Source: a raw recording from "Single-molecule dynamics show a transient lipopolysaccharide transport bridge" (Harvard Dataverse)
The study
The authors label one subunit at a time (LptA, B, C, D or E) and film single molecules in bacteria, inferred to be live Escherichia coli. These proteins carry LPS from the inner to the outer membrane. Other recordings alter LptC or inhibit LpxC.

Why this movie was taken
It is one of many recordings collected to track each subunit, here LptE, the outer-membrane lipoprotein, in untreated cells. Yellow to white is labelled LptE; the dye is not stated ("JF" and "IPTG" in the file name are unexplained). Blue is cell bodies from one inverted phase-contrast still taken about 32 s earlier and repeated in every frame, so it cannot show change and may be offset. TIRF lights only the cell side next to the coverslip. Frames are 0.10 s apart, 0 to 15.2 s, the start of a 51 s recording; no stimulus. The crop is a spot-rich 30.7 µm square, 0.080 µm per pixel, lightly smoothed, background-subtracted, with fixed contrast and no bleach or drift correction. Spots can vanish by bleaching, blinking or leaving the lit zone; some may be dye on the glass. Brightness and spot counts cannot be compared between movies.

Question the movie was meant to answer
Where do LptE spots appear in the cells, and how, if at all, do they move?

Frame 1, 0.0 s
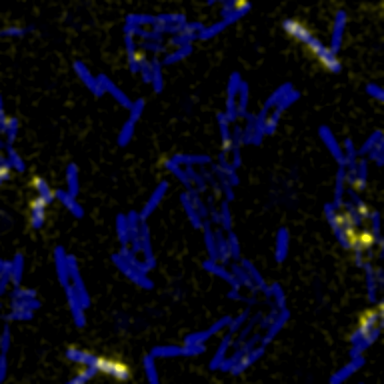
The Lpt machine carries LPS from the inner membrane, where it is completed, to the cell surface. In earlier work on E. coli, LptB2FG uses ATP to extract LPS and pass it through LptC and a periplasmic bridge of LptA to the LptD barrel. LptE, a lipoprotein anchored in the outer membrane, sits as a plug inside LptD, supports its assembly and helps insert LPS into the outer leaflet. Labelled LptE therefore probably reports mostly the LptDE translocon. This recording asks whether those molecules stay put, as expected in a crowded outer membrane or when tethered through a bridge, or wander along the envelope.

At the start, the rod-shaped cells lie singly and in packed microcolonies, and detectable LptE is very uneven among them. Most cells show little above background. A few carry discrete spots, including several in one cluster, while an isolated rod is labelled along nearly its whole length and another is brightest toward one end. The continuous signal probably means many overlapping molecules; the brightest spot may hold several. Uneven expression or dye uptake could explain the differences between cells, so unlabelled cells need not lack LptE. Some spots fall at cell edges, but the older cell outline limits their placement, and one frame cannot reveal mobility.

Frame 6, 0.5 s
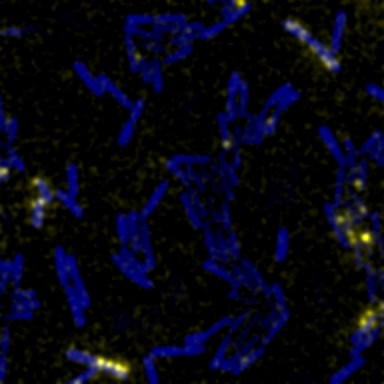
LptE is holding its position on this half-second scale. In the cluster of labelled cells, the separate spots keep the same arrangement in every frame, and the brightest shifts by no more than about 0.1 µm. A protein diffusing freely at roughly 0.1 µm²/s, a typical value for inner-membrane proteins, would wander about 0.4 µm in that time, so these molecules appear strongly confined. That fits LptE plugged into LptD within the crowded outer membrane, where neighbouring barrels and tightly packed LPS hinder movement. A bridge to the inner membrane could add a tether, but dye stuck to the glass would look just as still.

Spot brightness changes without displacement: a spot in the upper microcolony dims, as do some in the cluster, probably through blinking or bleaching. The densely labelled rod now resolves into several puncta along its length, but overlapping, flickering molecules could produce that pattern without any LptE moving.

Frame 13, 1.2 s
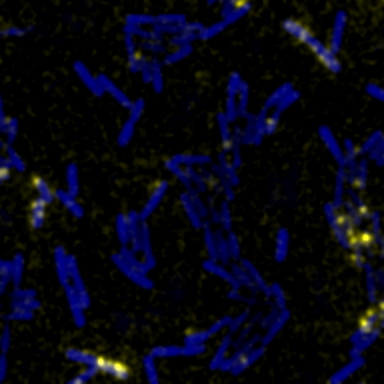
LptE remains confined as the watch extends to 1.2 s. The brightest spot in the labelled cluster has moved less than about 0.1 µm since the start, and its neighbours keep their spacing; free diffusion at 0.1 µm²/s would by now have carried a molecule roughly 0.7 µm. If these are single molecules, that puts any long-range diffusion at no more than a few thousandths of a µm²/s. It fits LptE held in LptD in the packed outer membrane, but does not show whether a bridge also anchors it.

Most of what changes is brightness. One cluster spot brightens in place, and a faint spot emerges just beyond the cluster from about 0.8 s, then stays put. A molecule recovering from a dark state is the likeliest cause, though one settling after fast, blurred movement is possible. The densely labelled rod goes from a row of puncta to two main peaks, which unequal flicker among crowded, stationary molecules could produce.

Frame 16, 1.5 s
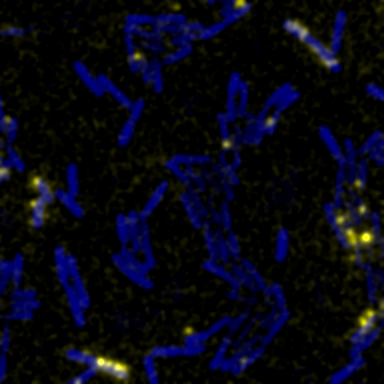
LptE still shows no directed or long-range movement; it mainly flickers where it sits. In the labelled cluster, the brightest spot remains in place. Two close neighbours swap relative brightness and blend into an elongated patch, which overlapping, blinking molecules can explain without a step. The faint spot beyond the cluster dims at its original position, which looks more like dye switching than LptE arriving and leaving. In the paired rods, signal on one side of the lower rod drops by about half by 1.4 s, probably one dye going dark, while a flank spot about 0.7 µm away stays lit at the cell edge. Such persistence fits LptDE held in the outer membrane.

The clearest new signal is a spot that switches on at 1.2 s just off a bent chain of cells near the lower microcolony, then holds its place. Its abrupt start suggests one dye lighting up, on LptE or on the glass. A diffuse patch beside an otherwise dim rod's tip lasts only from 1.2 to 1.3 s and is probably free dye. Weak signal about 2 µm from it, at a microcolony corner, was already there, so nothing need have jumped between the two.

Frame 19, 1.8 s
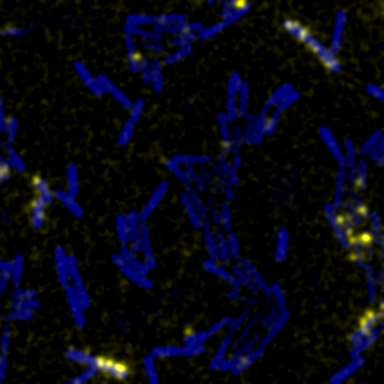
LptE molecules remain fixed in place, and the best evidence this time is that signals return where they had faded. The faint spot just beyond the labelled cluster, dimmer at 1.5 s, is clear again by 1.8 s with no visible shift. The two neighbours that had blended resolve once more, about 0.65 µm apart, with the lower one now stronger. This supports dye flicker on stationary molecules and makes it less likely that a fast-moving LptE arrived and left. Since blinking dye on the glass would do the same, it still does not prove that every spot is in the outer membrane.

Elsewhere, the paired-rod flank spot weakens by about a quarter without moving along the cell, a change small enough to be noise. The spot beside the bent chain stays lit at its own site. The densely labelled rod changes from two main peaks to a row of at least three, which reinforces that its puncta shift with flicker among crowded emitters rather than with LptE rearranging.

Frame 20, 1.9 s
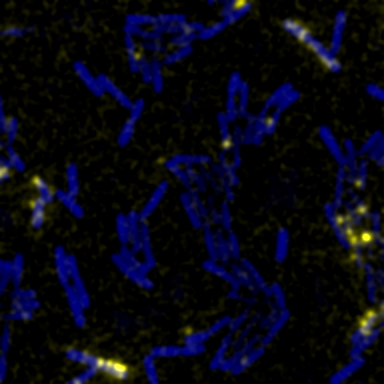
LptE did not visibly relocate in this 0.1 s step. The brightest spot in the labelled cluster and its neighbours hold their positions, while other LptE spots change only in strength. The upper-microcolony spot dims sharply in place, and the faint one just beyond the cluster weakens again. Two spots in the smaller group of cells between the microcolonies become sharper where faint signal already lay, and the paired-rod flank spot stays lit at its earlier site.

Because some spots brighten while others dim, a shared cause such as focus or illumination drift is unlikely to explain the changes. Independent dye flicker, or noise in such short exposures, is more probable. Molecules carried around the rod, out of the lit zone, should usually shift sideways as they fade, and none visibly does. One frame adds little to the case for confinement, and it cannot separate LptE held in the outer membrane from dye on the glass.

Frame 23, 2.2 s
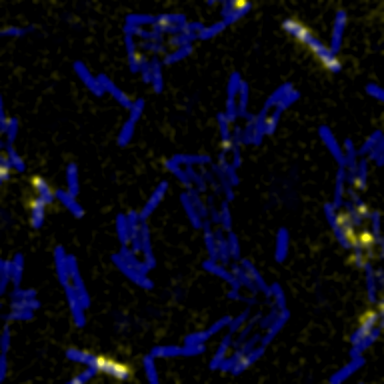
LptE still shows no travel at 2.2 s: the brightest spot in the labelled cluster and its neighbours keep their places while signals switch on and off around them. In the labelled cell end about 6 µm from the cluster, the strongest site loses about half its signal between 2.0 and 2.1 s, while its outer neighbour remains. The spot beside the bent chain of cells near the lower microcolony persists through 2.1 s and is gone by 2.2 s, still at the place where it lit at 1.2 s. Loss within one 0.1 s exposure suggests that one or very few dyes blinked or bleached. Because that spot lies just off the outlined cell, it could be dye on the glass. The paired-rod flank spot stays lit throughout.

A faint spot emerges in the upper microcolony from 2.0 s, but the older one there stays visible about 3.4 µm away, so it did not simply jump. In the cluster, the two close neighbours blend again as the lower dims, and the faint spot beyond them becomes diffuse. Overlap and noise explain these shapes better than LptE moving, though small local jitter remains possible.

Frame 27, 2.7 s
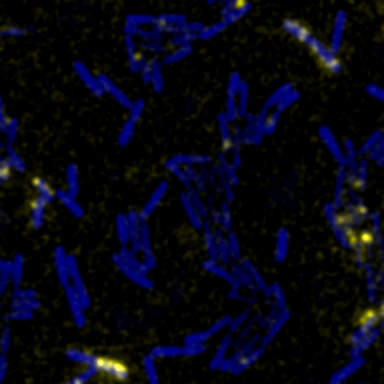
LptE still stays within its local area. By 2.7 s, free diffusion at 0.1 µm²/s would have carried a molecule about 1 µm, yet the brightest spot in the labelled cluster shows no visible displacement and the surrounding spots remain at their old sites. The cluster's upper neighbour stays clear through 2.6 s, then dims and looks diffuse at 2.7 s. With one exposure to judge by, blinking plus overlap with weaker molecules is likelier than LptE suddenly being released to diffuse. The faint spot beyond the cluster weakens from 2.4 s and is lost by 2.7 s, but it has recovered before, so this need not be permanent bleaching.

The closest thing to motion is in a labelled cell end about 6 µm from the cluster, where the peak shifts roughly 0.2–0.3 µm. Two lobes are visible at 2.4 s before one dominates, so unequal flicker between neighbouring molecules probably explains it, although a small step by LptE remains possible.

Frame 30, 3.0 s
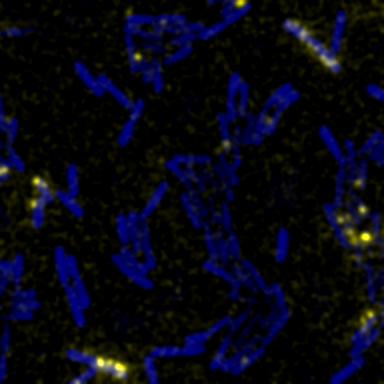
LptE is still held locally, and this interval strengthens the case for dye flicker over release and travel. The cluster signal that looked diffuse at 2.7 s is compact again by 2.8 s at the same site, as expected if its molecules never left. The upper-microcolony spot brightens at 2.8 s, almost disappears at 2.9 s and returns in place at 3.0 s. A different LptE replacing it at exactly that site within 0.1 s would be an unlikely coincidence, so a brief dark state probably explains the gap.

In the labelled cell end about 6 µm from the cluster, two peaks roughly 0.8 µm apart become distinct at 2.9 and 3.0 s. Their coexistence favours unequal flicker over a step by one molecule for the earlier shift of the peak there. LptE plugged into LptD could produce this stability, but the frames cannot tell crowding from a bridge tether.

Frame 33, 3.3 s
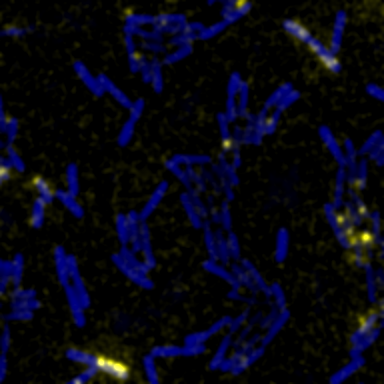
LptE stays local through 3.3 s, with the brightest cluster spot still in place and brightness changing around it. The clearest loss is on the paired rods: the flank spot, distinct at 3.0 s, falls to background by 3.2 s in essentially one step, as expected when a single dye blinks or bleaches. A weak glow near the same rod's lower tip, about 1.4 µm away, is noticeable once the flank is dark, but it was already present while the flank spot was lit. The two are therefore separate emitters, and no LptE needs to have run along the rod. Such a move within 0.2 s would have required about 2 µm²/s, far too fast for an outer-membrane protein.

Elsewhere, a spot in the small group between the microcolonies strengthens without shifting, while the upper-microcolony spot almost disappears and partly recovers at its old site. In the labelled cell end about 6 µm from the cluster, the outer of the two peaks fades and the inner remains, supporting two molecules flickering separately. Faint signal returns just beyond the cluster, too diffuse to place.

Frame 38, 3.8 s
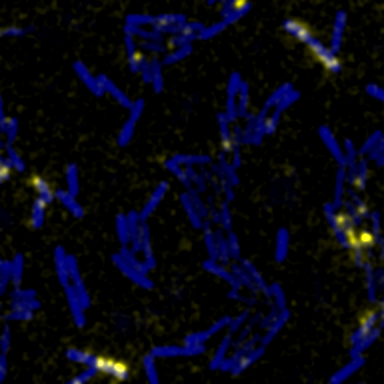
LptE stays in place through 3.8 s while several sites regain signal. On the paired rods, a spot brightens briefly at 3.7–3.8 s on the opposite side of the lower rod, about 0.7 µm from the flank site, which remains dark. Weak signal lay there beforehand, so a second molecule there probably flickered; the flank molecule need not have crossed the rod. The faint glow at the lower tip also persists.

In the labelled cluster, the brightest spot strengthens from 3.6 s and looks broader sideways, while its centre shifts by no more than about 0.1 µm. The two close neighbours brighten and merge into one elongated patch. Nearby LptE molecules returning from dark states could explain both shapes, though small local jitter is possible. The upper-microcolony spot fades at 3.4 s and recovers in place, as does the spot in the small group, which then dims again. A brief focus change may contribute to the shared brightening near 3.6 s, but it cannot explain all these unequal changes.

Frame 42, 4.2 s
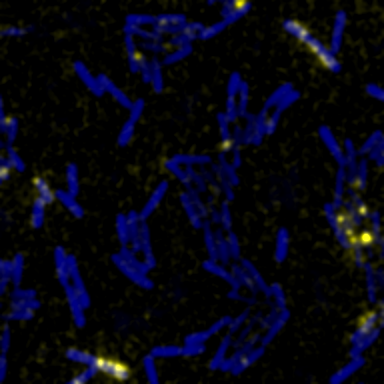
LptE stays confined through 4.2 s, and two blurred shapes in the labelled cluster now resolve. The elongated patch separates into two compact spots about 0.7 µm apart, close to the spacing seen at 1.8 s, so these neighbours kept their places while their signals overlapped. The brightest spot is round again at its old centre, making its sideways broadening at 3.8 s more likely a passing emitter or noise than drift. After 4.2 s, displacement below about 0.1 µm would put long-range diffusion under roughly 0.001 µm²/s, if that spot is a single LptE in the envelope rather than several molecules or dye on the glass.

Elsewhere, dyes flicker in place: a cluster spot near the brightest strengthens by 4.1 s, and the upper-microcolony spot peaks at 4.0–4.1 s and dims. On the lower paired rod, the brief spot opposite the flank site fades by 3.9–4.0 s, and the flank site stays dark. The spot at those rods' upper end drops to about half between 4.0 and 4.2 s without visibly sliding along the cell, probably as one of several dyes goes dark.

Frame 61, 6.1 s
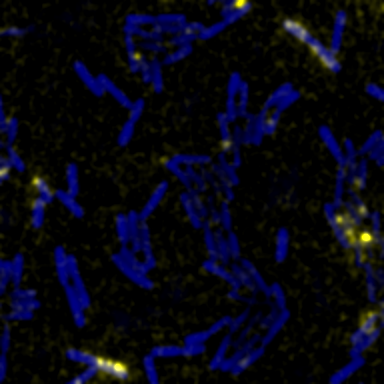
LptE is still confined at 6.1 s: the cluster's brightest spot lies within about 0.1 µm of its starting place, where free diffusion at 0.1 µm²/s would have carried a molecule about 1.6 µm. If it is one LptE, long-range diffusion is below roughly 0.0005 µm²/s, consistent with a barrel-bound lipoprotein in the packed outer membrane; an aggregate or dye on the glass would also fit.

Dyes switch at fixed sites, several in single steps. The paired-rod flank site, dark since 3.1 s, relights at 5.2 s at the same place with about half its former signal. The rods' upper-end spot partly recovers, supporting a dark state over sliding. In the upper microcolony, the spot that lit at 2.0 s stays put for 4 s and is lost in one step at 6.1 s, behaving much like a single dye on a held molecule.

In the labelled cell end about 6 µm away, another site switches on near 5.4 s, about 0.9 µm from the existing peak. With the earlier sites it makes the LptE signal seem to curve around the tip, so the curve is better read as several emitters than as a continuous envelope outline.

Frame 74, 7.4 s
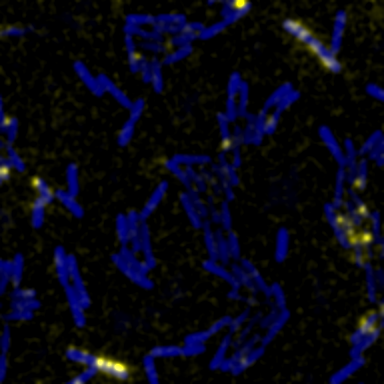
LptE remains anchored through 7.4 s, and the main change is a loss of signal at the cluster's brightest spot. It stays strong through 7.2 s, then dims clearly by 7.4 s without vanishing or moving more than about 0.1 µm. The spot just above it brightens, so a shared focus or lamp change is unlikely. Partial loss suggests that several dyes sit there, one or more of which blinked or bleached. That would make it a poor single-molecule gauge of diffusion, though one exposure could be a passing dip.

The spot about 1 µm from the brightest is strong again by 6.3 s, at its old site, as expected of held LptE with a switching dye. In the labelled cell end about 6 µm away, the outermost site drops by about half at 6.3 s, and by 7.0 s the apparent curve has separated into two compact spots. Partial curvature is back at 7.4 s as their strengths change. A few held molecules switching separately explain this; the shape by itself does not place LptE in the envelope, or show whether crowding or a bridge holds it.

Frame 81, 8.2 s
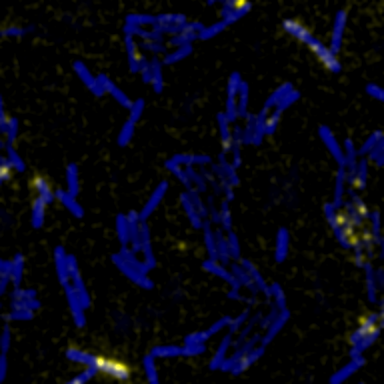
LptE remains confined while the cluster's brightest site loses much of its signal. After the first dimming at 7.4 s, the site is weak by 7.7 s, partly recovers around 8.0 s and is faint at 8.2 s, having lost at least two thirds of its signal while its centre stays within about 0.1 µm. Several dyes bleaching or entering dark states one after another fits this better than LptE leaving, since the neighbour about 1.1 µm away was already visible beforehand. Bleaching and a reversible dark state cannot yet be told apart. Fading argues against a permanently bright aggregate, but not against dye on the glass.

In the labelled cell end about 6 µm away, the signal forms two compact spots by 8.2 s, roughly 1 µm apart, at sites already lit. That fits separate held molecules. A lone spot appears outside the outlined cells only at 8.2 s; dye landing on or blinking at the glass is likelier than LptE.

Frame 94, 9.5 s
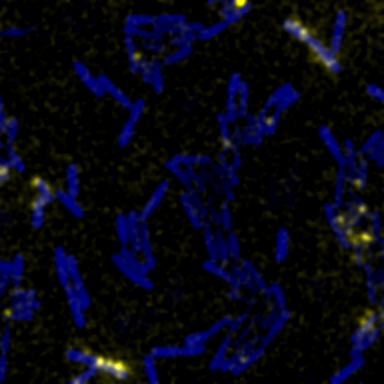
LptE is still confined at 9.5 s, and the cluster's brightest site has regained part of its signal. It strengthens in place by 8.8 s, dips at 9.1 s and is again the strongest cluster spot at 9.3–9.5 s, its peak within about 0.1 µm of its position before the loss, though still well below its earlier strength. Reversible dark states therefore explain at least part of the dimming, and a new LptE landing at the same site is less likely. The spot above the cluster also fades and returns in place between about 8.3 and 9.5 s, so a slight local change in illumination depth could contribute. The left-hand neighbour stays bright throughout, which argues against a general focus loss. The brightest site looks stretched sideways at 9.5 s, probably from an overlapping emitter or noise, though local jitter is possible.

The neighbour about 1.1 µm away blurs as this site recovers, but both are distinct at 8.8 s, so LptE did not simply transfer between them. In the labelled cell end about 6 µm away, the two spots blend into a weak, diffuse patch, which dimming and overlap explain more readily than release. The lone spot outside the cells lasted one exposure, fitting transient dye on the glass.

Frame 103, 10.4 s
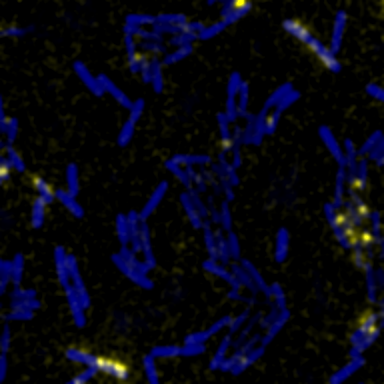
LptE stays confined through 10.4 s, and the labelled cluster now shows this at several sites rather than one. Free diffusion at 0.1 µm²/s would have carried a molecule about 2 µm by now, yet as the cluster's spots strengthen between 9.8 and 10.4 s they return at their earlier positions. Two lower ones separate again, about 0.7 µm apart. The brightest site is compact by 9.6 s with no shift, so its sideways stretch at 9.5 s was probably overlap or noise. Better focus might sharpen the whole cluster, but signal in the densely labelled rod weakens at the same time, so dye recovery probably contributes.

On the paired rods, the flank site steps up at 9.8 s, holds for about 0.6 s and drops sharply at 10.4 s. Its position matches the spot that was lit there until 3.0 s, so a molecule held at that site has probably cycled through dark states.

In the labelled cell end about 6 µm away, the diffuse patch again contains a compact inner spot, roughly 0.9 µm from a weaker outer glow, favouring flicker over release. A lone spot beside an unlabelled rod, seen only at 10.2 s, is more likely dye on the glass.

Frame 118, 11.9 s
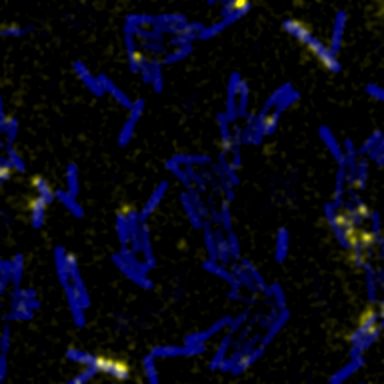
LptE stays confined through 11.9 s, and the paired rods show again that its signal returns to a used site. A flank spot on the lower rod emerges after 10.6 s, is clear by 11.5 s and remains so at 11.9 s. It lies within about 0.05 µm of the flank position that was lit until 3.0 s, went dark at 3.1 s and has relit in steps since 5.2 s. Weaker signal beside the upper rod, about 1.7 µm away, stays visible, so LptE need not have crossed between rods. A dye leaving a dark state is likelier, although a different molecule at the same site is possible.

In the labelled cluster, the uppermost spot dims in place by 11.6 s while the brightest stays put, and the upper-microcolony spot peaks at 11.6–11.7 s without shifting. A spot well outside the cells shows only at 11.6–11.7 s and is probably dye on the glass. Two spots switch on at the ends of otherwise dim cells, one at 11.8 s and one at 11.9 s. They could be LptE in sparsely labelled cells or dye on the glass; one or two exposures cannot decide.

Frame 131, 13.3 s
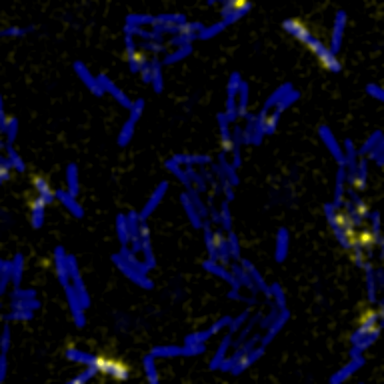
LptE at the labelled sites stays confined, and one of the spots that lit at otherwise dim cell ends at 11.8–11.9 s gives a brief single-molecule-like track. It holds its place at the rod's tip to within about 0.1 µm through 12.6 s, when free diffusion at 0.1 µm²/s would have carried it about 0.5 µm, then dims at 12.8 s and is all but gone by 12.9 s without visibly sliding along the cell. Abrupt appearance, steady signal and rapid loss suggest one or very few dyes. The other, at the end of a packed group, starts at similar strength and is gone by 12.2 s. Persistence rules out a one-frame noise peak, but not dye on the glass.

At 13.3 s a new spot lies about 2 µm from the vanished tip spot, outside the outlined cells. After a dark gap, transient dye is likelier than LptE having travelled there. In the labelled cluster, the brightest site keeps its position within about 0.1 µm, while a spot above the cluster strengthens where weak signal already lay, again fitting dye recovery on held molecules.

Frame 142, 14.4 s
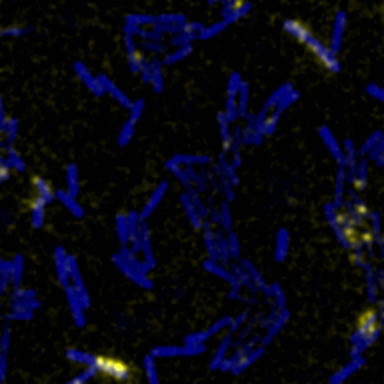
LptE keeps its local positions through 14.4 s, while signal shifts among sites that were already lit. The labelled cluster's brightest site weakens gradually, by about 40% between 13.3 and 14.4 s, yet its centre moves only about 0.1 µm. Its left-hand neighbour remains strong through 13.9 s, dims, recovers at 14.2 s and dims again in place, while weaker signal between the two sites strengthens. Such unequal changes point to independent dye switching or partial bleaching rather than exchange of LptE between sites.

In the labelled cell end about 6 µm away, the inner spot dominates at 13.7 s and an outer one matches or exceeds it by 14.0 s while the inner stays lit. By 14.4 s the outer signal is an elongated patch of two sites. All these sites, up to about 1 µm apart, were visible at 13.5 s, so alternating emitters explain this better than one LptE shuttling.

The spot outside the cells at 13.3 s lasted one exposure, supporting transient dye or noise. Crowding and bridge tethering remain indistinguishable.

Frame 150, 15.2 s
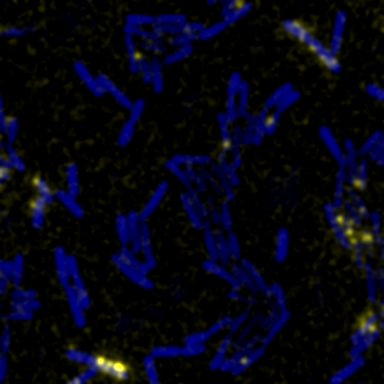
LptE stays locally confined to the end of this 15.2 s stretch, and its signal keeps changing site by site. In the labelled cluster, the upper spot dims abruptly by 14.5 s and stays weak in place, while a strong lower spot peaks at 14.7–14.8 s and the left-hand spot becomes more compact, both at their old positions. Opposite changes in neighbours again favour dye switching or partial bleaching over LptE exchange. In the labelled cell end about 6 µm away, the outer signal becomes diffuse while the inner spot persists.

Two spots in the small group between the microcolonies, and one in the lower microcolony, sharpen where faint signal already lay.

Free diffusion at 0.1 µm²/s would have carried a molecule about 2.5 µm by now. The sustained sites instead fit LptE held in LptD within the packed outer membrane, although multiple dyes per site and dye on the glass limit that inference. Whether a bridge adds a tether needs comparison with the other subunits and perturbations.

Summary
LPS is extracted from the inner membrane by LptB2FG, passes along an LptC–LptA bridge and reaches the surface through LptD, which LptE partly plugs (PMC10567701). The signal therefore probably reports outer-membrane translocons, although any tagged LptE in excess of LptD would be included. From 0 to 15.2 s, LptE held its places while its dyes switched. A paired-rod flank spot went dark in essentially one step at 3.1 s, relit partly at 5.2 s and was strong again by 11.5 s, within about 0.05 µm of its old place. Another in the upper microcolony lit at 2.0 s, stayed put and was lost in one step at 6.1 s. The cluster's brightest site lost at least two thirds of its signal from 7.3 to 8.2 s, partly recovered from 9.3 s and weakened again after 13.3 s, its centre staying within about 0.13 µm. Neighbouring sites blended and resolved at unchanged spacing. In a labelled cell end, separate sites switched on and off and only seemed to form a moving or curved signal. Spots outside the cells at 8.2 and 13.3 s lasted one exposure, probably free dye or noise. No LptE visibly travelled along a cell.

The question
Partly. LptE appears as discrete spots in a minority of cells, some at cell edges and tips, and as overlapping signal along one rod. All 40 persistent spots measured lie within 0.4 µm of an outlined cell, a zone covering 40% of the field, so dye scattered over bare glass is unlikely to explain them. The older outline and blurred spots still prevent firm placement in the envelope or at poles. Movement is answered better: at nine well-resolved lasting sites, mean squared displacement is about 0.003 µm² after 0.1 s and barely more after 10 s, putting long-range diffusion below about 0.0001 µm²/s. The same tracking finds clear spreading of LptC and LptB in other recordings of this study, and much less for LptD. Elsewhere, the outer-membrane receptor CirA moved at about 0.018 µm²/s within 0.54 µm domains (PMC13043748) and FepA within a 0.18 µm radius (PMC5147803). LptE here seems stiller, so crowding of that kind may not be the whole cause; a bridge tether is possible but not shown, and cells pressed on the glass could contribute. Choosing lasting spots, several dyes per site and fast molecules blurred within an exposure limit this.

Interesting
1. LptE labelling differs sharply between cells, even neighbours, throughout. This could reflect uneven expression, or dye entering only leaky or damaged cells. The difference is clear, its cause unknown. A constitutive reporter, a viability stain and LptE immunostaining would separate these.

2. In one lower rod, LptE stays concentrated toward one end at 0, 3.8, 9.5 and 15.2 s. Growing E. coli segregate old outer-membrane proteins toward the poles (PMC9242858), so this end may hold older LptE. Confidence is low, since the outline could hide a cell boundary. Pulse-chase labelling with pole-age tracking and a membrane dye would test it.

3. The cluster's brightest site probably holds several dyes: it dims partially and recovers, and before 7.3 s it was at least 2.5 times as bright as three brief spots of closely matching strength that switched on and off like single dyes. It might be a group of LptDE complexes, like the outer-membrane protein islands described elsewhere (PMC6054660). Several dyes is likely; a true island is a guess. Bleaching-step counts, two-colour LptD–LptE imaging and a dye-only control on cells lacking the tag would help.

